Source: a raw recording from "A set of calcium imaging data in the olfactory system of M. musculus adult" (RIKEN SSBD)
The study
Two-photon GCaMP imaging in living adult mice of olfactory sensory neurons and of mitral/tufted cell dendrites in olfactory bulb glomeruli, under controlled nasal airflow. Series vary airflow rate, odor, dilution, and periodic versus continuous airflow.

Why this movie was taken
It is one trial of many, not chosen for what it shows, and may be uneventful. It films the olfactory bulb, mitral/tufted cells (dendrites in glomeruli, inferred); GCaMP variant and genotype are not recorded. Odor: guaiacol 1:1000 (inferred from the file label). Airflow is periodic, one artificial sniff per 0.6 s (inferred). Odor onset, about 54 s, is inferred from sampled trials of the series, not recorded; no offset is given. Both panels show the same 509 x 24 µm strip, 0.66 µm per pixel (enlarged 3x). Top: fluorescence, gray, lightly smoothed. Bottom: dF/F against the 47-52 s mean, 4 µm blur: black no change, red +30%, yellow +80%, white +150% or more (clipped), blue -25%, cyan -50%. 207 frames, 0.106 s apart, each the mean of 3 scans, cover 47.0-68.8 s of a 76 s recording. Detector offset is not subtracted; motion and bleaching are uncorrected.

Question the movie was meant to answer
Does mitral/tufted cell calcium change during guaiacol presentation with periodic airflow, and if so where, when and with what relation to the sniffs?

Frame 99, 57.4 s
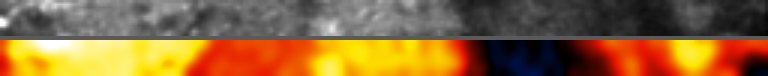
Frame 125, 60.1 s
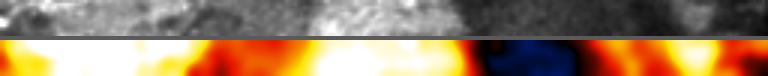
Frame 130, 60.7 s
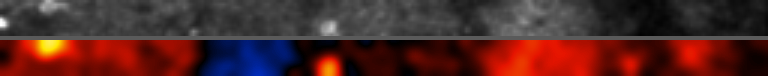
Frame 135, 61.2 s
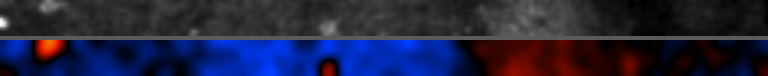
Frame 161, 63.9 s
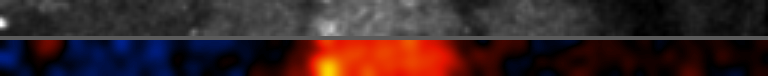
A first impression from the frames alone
Seesaw: the early-phase glomerulus overshoots only while its strongly driven neighbours are silent, and shrinks as the middle one restarts. Seen: it peaks at 25-30% at 60.7, 61.3 and 61.9 s, more than twice its roughly 11% pre-odor peaks. The first large peak comes on the very first sniff after the drive collapses. By 62.6-63.2 s, when the middle glomerulus is back at 40-53%, its peaks are 11-17%. Inference: its airflow drive may be normalized by neighbour activity through periglomerular or short-axon cells, so the overshoot would unmask input normally divided down. Intrinsic rebound decaying over about 2 s is the main alternative, because only one such episode exists in this trial.

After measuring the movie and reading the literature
Suppressed glomerulus overshoots after odor; cause unresolved
In one trial, a patch of mouse smell-circuit dendrites that an odor had suppressed flared above normal for three artificial sniffs after the odor's effect ended; the recording cannot say whether this is a rebound or release from its neighbours.

The tests that would decide the cause cannot be run: there is one glomerulus, one episode, no other movie, no trial in which the neighbour stays silent, no axon recording and no manipulation. What follows is what is seen, then what is inferred.

Seen: in this strip of olfactory bulb, guaiacol drives several neighbouring glomeruli strongly and suppresses G4, an early-phase glomerulus that answers each artificial sniff of air. When the drive collapses, 3 of 3 sniffs in G4 peak at 44-50%, above all 12 pre-odor peaks (maximum 31%), and 0 of 11 later peaks do. The change fills G4, has no motion behind it and is opposite in sign to most of G2 and G3. The description needs narrowing: only 1 of 3 within-sniff amplitudes exceeds the pre-odor range, while 3 of 3 sniff means do. It is mostly a raised level, not a doubled airflow response.

Does the adjacent glomerulus (G3) control it? A graded seesaw looks unlikely. With G3 up to five times its pre-odor size, G4's peak is clearly below baseline in 0 of 11 sniffs, and its peaks do not follow G3 then (r = +0.14) or before odor (r = -0.16, n = 12). G4's peak has already dropped one frame before G3's strong burst, but a weak, normal-sized G3 pulse precedes it, and one frame is little.

Measurements also go against the rebound. A decay beats G3 for the sniff mean only if the first sniff is included; without it a step, or G3 itself, does as well or better. For peaks a step is best throughout. G4's mean remains above baseline in 11 of 11 late sniffs, though stray-light correction removes this. Suppression had eased before the overshoot, also uncertain because of stray light. During odor, G4 tracks G2 inversely (r = -0.97, n = 10), as lateral inhibition would predict, but time is confounded.

Inferred: rebound after suppression, in bulb or sensory axons, is the leading reading at about 55%; release from wider population inhibition about 25%; a threshold-like effect of G3 about 12%; graded G3 control about 5%; artefact about 3%.

The nearest opened paper found rebound in 4 of 7 odor-inhibited juxtaglomerular neurons; suppressed mitral/tufted glomeruli scaling with field excitation and strong lateral inhibition mostly onto early-phase neurons are also in print. What is left is one instance in the dendrites of one mitral/tufted glomerulus. The probable source paper could not be read. Interest is modest; many trials with and without a G3 restart, plus axon imaging, would decide.

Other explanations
1) Release from inhibition by the odor-driven population, many members outside the strip. About 25%. For: G4 dips when neighbours peak within odor sniffs; in odor its mean falls with G2 (r = -0.97) and G3 (r = -0.75, n = 10). Against: a linear slope from earlier sniffs predicts +0.4 to +1.7% where +19 to +34% is seen (crude if inhibition saturates or stray light masks suppression). Time is confounded with G2. Unseen inhibitors are untested.

2) Threshold or saturating inhibition by G3. About 12%. For: G4 drops between 61.87 and 62.47 s, right after G3's first weak pulse; without the first sniff, "G3 above or below 20%" is the same partition as the time step and fits best jointly (AICc 52.0 peaks, 42.0 mean). Against: with all 14 sniffs it fits poorly (68.1, 65.1), perhaps because G3's 29% there is decaying indicator.

3) Graded normalization by G3 (the first reader's main view). About 5%. For: same-sniff G3 correlates across the offset (slope -0.30), and without the first sniff G3 predicts as well as decay. Against: after 62.3 s no relation (r = +0.14, n = 11); pre-odor none clear (r = -0.16 same sniff, -0.29 previous, n = 12); G4 not below baseline with G3 up to five-fold.

4) Artefact. About 3%. Registration flat; overshoot confined to G4 and opposite in sign to most of G2 and G3.

Sensory-axon origin (about 20%) is included in the best explanation: suppression starts with the first odor sniff, but no axon recording exists; a general airflow step is unlikely since G1-G3 lose airflow modulation at 61-62 s.

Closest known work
PMC3578271 (opened), the nearest: odor-inhibited mouse juxtaglomerular neurons resume firing rapidly after odor, and 4 of 7 rebound above the prestimulus rate (Fig. 4C per text). Same: inhibition then post-odor overshoot in vivo. Left as new: the overshoot in M/T dendrites of one glomerulus, riding on artificial sniffs, coinciding with neighbour silence (1 episode).

PMC11908152 (opened): M/T glomeruli suppressed in proportion to field excitation; model divides each glomerulus by population activity. Same: normalization idea and suppressed glomeruli. Differs: no rebound analysis in the passages read; it cites a study (Economo 2016, not opened) in which excitation predicted the amount of suppression poorly.

PMC6367436 (opened): strong lateral inhibition comes from few surrounding glomeruli, mostly onto neurons locked to the first half of the respiration cycle. Compatible with lateral inhibition of an early-phase glomerulus; no post-odor overshoot in the passages read.

PMC13116878 (opened): basal, airflow-dependent glomerular activity. PMC7335155 (opened): antagonism in sensory neurons; no rebound in the passages read. PMC5719977 (opened): searched terms for rebound or offset gave no match.

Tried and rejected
Motion: none. Clipping: 0.04% of gray pixels at 255. ROI choice: half-ROIs agree. Averaging and excerpting: frames are means of 3 scans, about 5.6 per sniff, so a peak can be under-sampled and the one-frame order is weak; this scatter is part of the pre-odor SD of 4.9% and cannot make three peaks of 44-50%. Smoothing cannot create a sign opposite to the neighbours. The 47-52 s baseline sets the zero and scale only; gray contrast and gamma are inverted, but any unknown offset changes all percentages. The strip hides most neighbours.

Stray light: G4 regresses on G3 at 0.129 +/- 0.014, but late elevation is smaller in the gap between them (+5 x10^-3 at column 470) than in G4's core (+16 to +18), so simple bleed-through is unlikely. Subtracting 0.06 or 0.12 of G3 leaves the overshoot and returns late G4 to about baseline, and makes late-odor suppression deeper (-10 to -20% rather than -2%), so "not below baseline" is firmer than "above".

Earlier claim withdrawn: that decay beats G3. It depends on the first sniff. My first AIC comparison also used unequal sniff numbers; a check uses equal ones. Within-sniff truncation by the larger G3: not evident. G1 as predictor: no relation (slope 0.005). Gradual return of G1 and G2 after 62 s: not separable from time.

